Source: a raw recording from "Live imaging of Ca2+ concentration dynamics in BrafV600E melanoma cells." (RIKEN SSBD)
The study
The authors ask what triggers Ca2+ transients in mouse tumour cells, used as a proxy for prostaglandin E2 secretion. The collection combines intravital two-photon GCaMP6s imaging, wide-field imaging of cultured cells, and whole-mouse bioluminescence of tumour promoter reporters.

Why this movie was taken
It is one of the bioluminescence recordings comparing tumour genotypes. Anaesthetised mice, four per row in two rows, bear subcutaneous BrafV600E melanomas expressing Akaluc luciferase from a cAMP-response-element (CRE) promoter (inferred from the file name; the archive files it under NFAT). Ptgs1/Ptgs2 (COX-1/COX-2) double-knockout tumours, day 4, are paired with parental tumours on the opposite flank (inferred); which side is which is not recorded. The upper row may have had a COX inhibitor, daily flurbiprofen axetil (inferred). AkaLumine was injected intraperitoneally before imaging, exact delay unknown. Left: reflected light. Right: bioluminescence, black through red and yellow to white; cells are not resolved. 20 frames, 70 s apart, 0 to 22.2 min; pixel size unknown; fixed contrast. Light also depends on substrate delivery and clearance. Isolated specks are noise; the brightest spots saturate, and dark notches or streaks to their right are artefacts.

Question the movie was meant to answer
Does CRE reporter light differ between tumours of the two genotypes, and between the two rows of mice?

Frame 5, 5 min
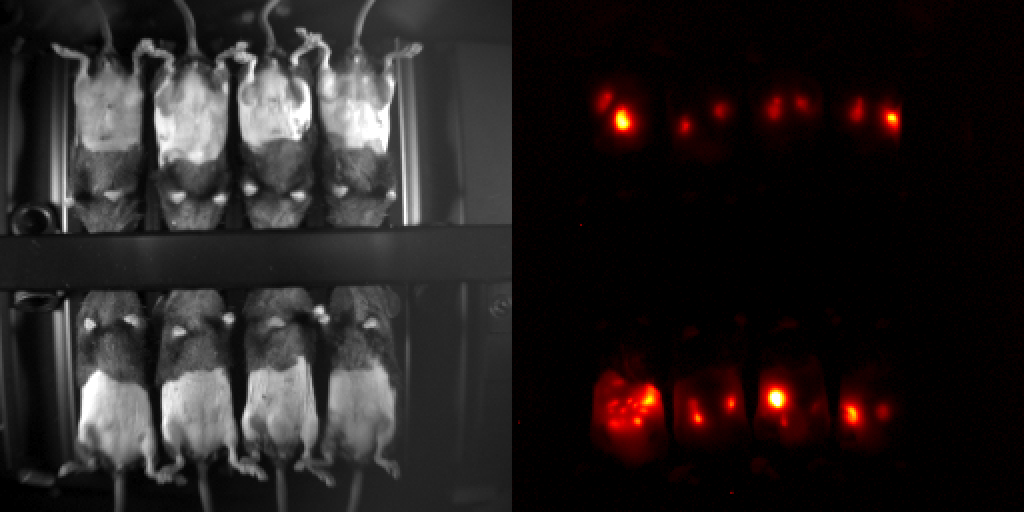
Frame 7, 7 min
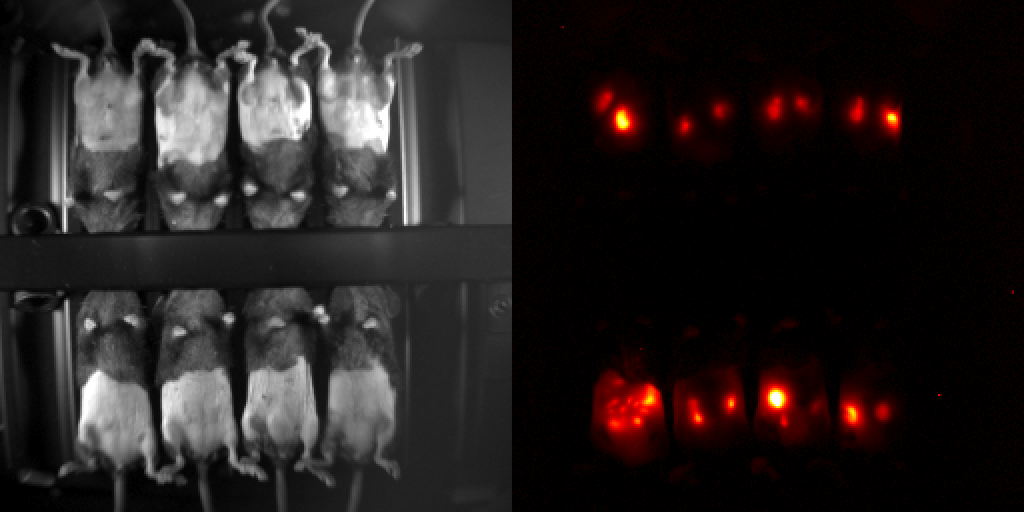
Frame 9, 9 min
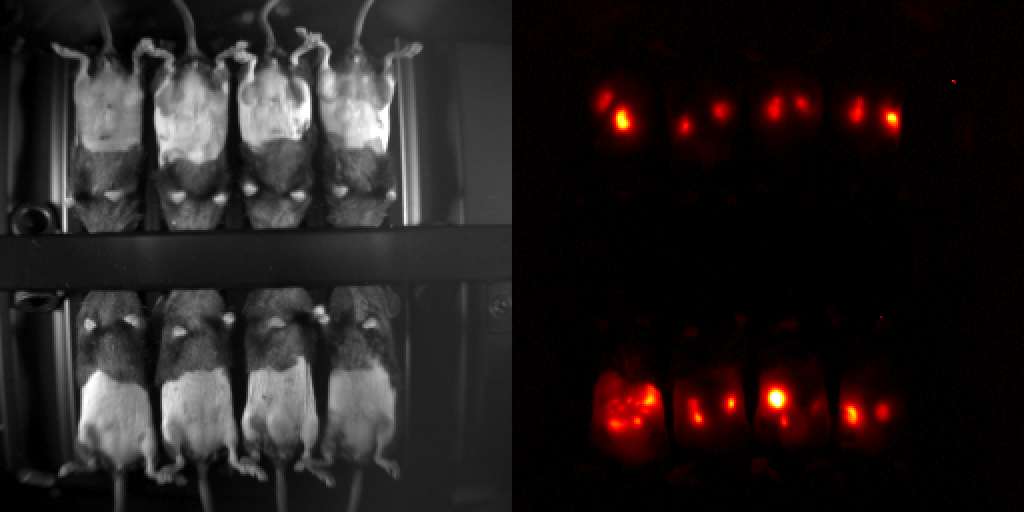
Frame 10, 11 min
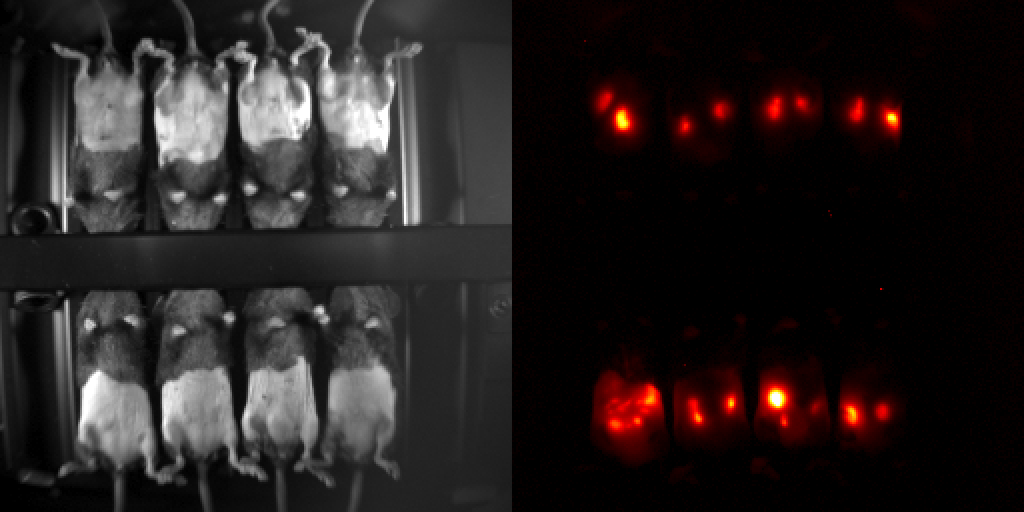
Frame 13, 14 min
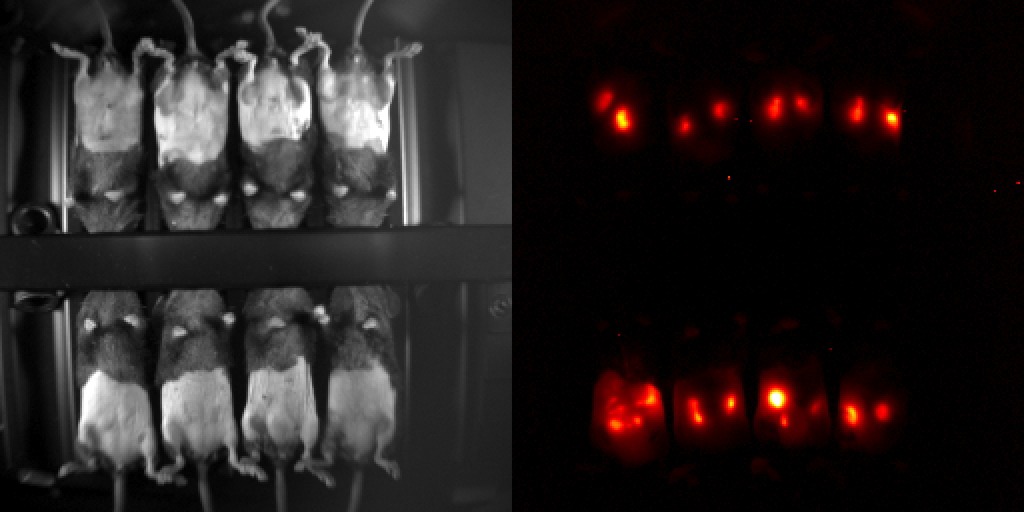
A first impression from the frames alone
Many small trunk foci merge and shift while a lower deposit rises, in a body that stays still. Seen: this mouse glows across the trunk from frame 1 with many small foci. From about frame 5 to 13 the central foci dim, shift or merge, and a lower-left deposit goes from inconspicuous to one of the brightest spots (about six-fold by the notes), while the reflected-light outline stays put. Known: Akaluc light needs enzyme and substrate in the same place, so AkaLumine moving in the gut or peritoneal fluid should not make bright mobile foci without enzyme. Inference: the notes favoured moving substrate. Reporter-bearing tumour cells seeded on mobile gut or mesentery, bathed directly by intraperitoneal AkaLumine, fit better. They would explain the high light at time zero, the lack of an early rise and the moving foci together. Sequential filling of fixed deposits, which only looks like motion, remains possible.

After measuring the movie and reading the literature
Fading trunk lights beside an ordinary filling tumour
In one of 24 mice, about seven small glowing spots in the trunk faded over 22 minutes and two of them briefly seemed to join, while a lower-left spot brightened in place like an ordinary tumour being supplied with its light-making chemical; whether the small spots really moved, and what tissue they sit in, is untested.

The decisive tests, dissection, a belly-side or faster scan and a tumour-free mouse given AkaLumine, cannot be run on this file, so tissue and cause remain untested. The pattern was seen in 1 of 24 mice, and the only good sign of motion is one event.

A bioluminescent spot needs luciferase and substrate together. Its time course therefore shows how substrate arrives, and a change of place might show movement of enzyme-bearing tissue.

The lower-left deposit, which the first reader joined to the motion, is probably ordinary. It stays in place and brightens 8.3-fold, smoothly from frame 1, as do most of its neighbours' tumours (correlation at least 0.94 for 6 of 8). I infer an implanted flank tumour supplied by the blood. A rise to a peak at 10-20 min is known for D-luciferin (PMC2910476).

The rest of the trunk light does the opposite. The right flank spot and about seven small foci are brightest in the first few frames, then fade. Rising and falling deposits in one animal cannot follow from injection order alone. Early, direct access of substrate to the fading cells can explain them. The first upper mouse also has one fading and one rising spot, but no multiple foci.

Do the small foci move? The skin outline shifts by at most 0.12 px. Four of seven foci have tracked shifts of 1.3-2.2 px and three do not; 2 of 37 control tracks reach 1.3 px. However, a simulation with fixed sources of changing brightness gave shifts of 1.8 and 2.7 px for two of these foci, so I no longer count drift as evidence. At frames 10-12 two foci become a streak and then one focus, and light at the mid-point exceeds what the fixed sources predict. Peaks present only in mid-sequence number 8 detections here and 0 or 1, single-frame, in each other mouse. A fixed source lit for about three frames remains possible.

Ectopic reporter cells on gut, mesentery or omentum and fixed superficial deposits lit in turn are therefore about equally likely, 40% each. Sharp foci, 1.4-1.8 px wide in a 35-px trunk, speak against deep gut if the mice are prone, which I could not establish. Enzyme-free AkaLumine light is known from liver and does not match.

The source paper was not available. The nearest paper opened, PMC8803776, reports early-peaking and later-rising AkaLumine kinetics; what is left is their coexistence with many small foci in one mouse. This looks like a technical anomaly that would contaminate the genotype comparison in that mouse, not tumour biology.

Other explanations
1. Fixed deposits under the skin or on the body wall, lit in turn as substrate spreads and clears: about 40%, level with mobile viscera. For: sharp foci; fixed sources give the same tracked drifts; (62,210) immobile. Against: needs an extra source lit for only about 3 frames at the mid-point.
2. Moving substrate or enzyme-free AkaLumine light: about 8%. For: AkaLumine alone gives light in naive mice. Against: published as hepatic (PMC7660630, PMC8803776); no such foci in the other 23 mice.
3. Patchy fur or pigment over diffuse light: about 4%. Skin looks evenly shaved (overlay only) and the pattern changes while the skin does not.
4. Camera, contrast, drift or processing artefact creating the foci: about 2%.
5. CRE-promoter change: about 2%; transcription and reporter turnover are too slow for opposing changes within minutes (established knowledge).
6. Early injection of this mouse alone cannot give decay and an 8-fold rise together, but may add to it.

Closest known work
Nearest opened: PMC8803776 (passages). Intraperitoneal AkaLumine with AkaLuc cells gives a peak near 5 min then a rapid drop, changing from day 3 to an increase over time; hepatic background in naive mice. Same: both falling and rising kinetics occur. Differs: intravenous stromal cells; not both in one animal; no shifting foci in the passages read. Left as new: both kinetics side by side in one mouse with many small foci, and one possible merging event.
PMC7660630 (opened): AkaLumine liver background in non-transplanted mice. Same substrate; differs in site.
PMC2910476 (opened): blood-borne D-luciferin, signal rises to a peak at 10-20 min; intraperitoneal injection can rarely enter bowel. Same: the rise of the deposit. Differs: substrate, no early-bright foci.
PMC5480036 (opened): luciferase Giardia form discrete foci in mouse gut. Same: gut foci visible from outside. Differs: lumen organism; no minute-scale motion in passages read.
PMC2409642 (opening of abstract only): light from tumour cells grown intraperitoneally in rats; planned seeding.
PMC7966380 (opening of abstract only): gut motility imaged with an absorber, no reporter cells.

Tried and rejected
Centroid drift as proof of motion: withdrawn, because the fixed-source simulation reproduces drifts over 1.7 px in 2 foci. With start positions only, the simulation gives at most 0.6 px for small foci, but its fit in the foci area worsens from 12% to 26%; start+end positions also leave 12-22%, so neither model is complete. NMF: 7.1% residual at rank 2 against up to 6.4% in other mice, not decisive. A raw transient-pixel test also fires in control tumours that brighten and fade in place; replaced by the displaced-peak test. Frame-to-frame shape change is 0.04-0.19 against 0.01-0.075 in four controls, but the foci window is larger and holds more sources, so it is only supportive. A first, constant total included the neighbouring mouse; corrected to a 23% fall. Some faint control foci also showed centroid shifts above 1 px with a window-centroid method. Posture unresolved.
Could processing produce it? The 8-bit gamma palette, 2x enlargement and fixed contrast act alike on all mice and frames and do not create foci in one mouse. They do limit precision, two-dimensional projection can make sources at different depths seem to merge, and 70-s sampling can turn sequential lighting into apparent motion.

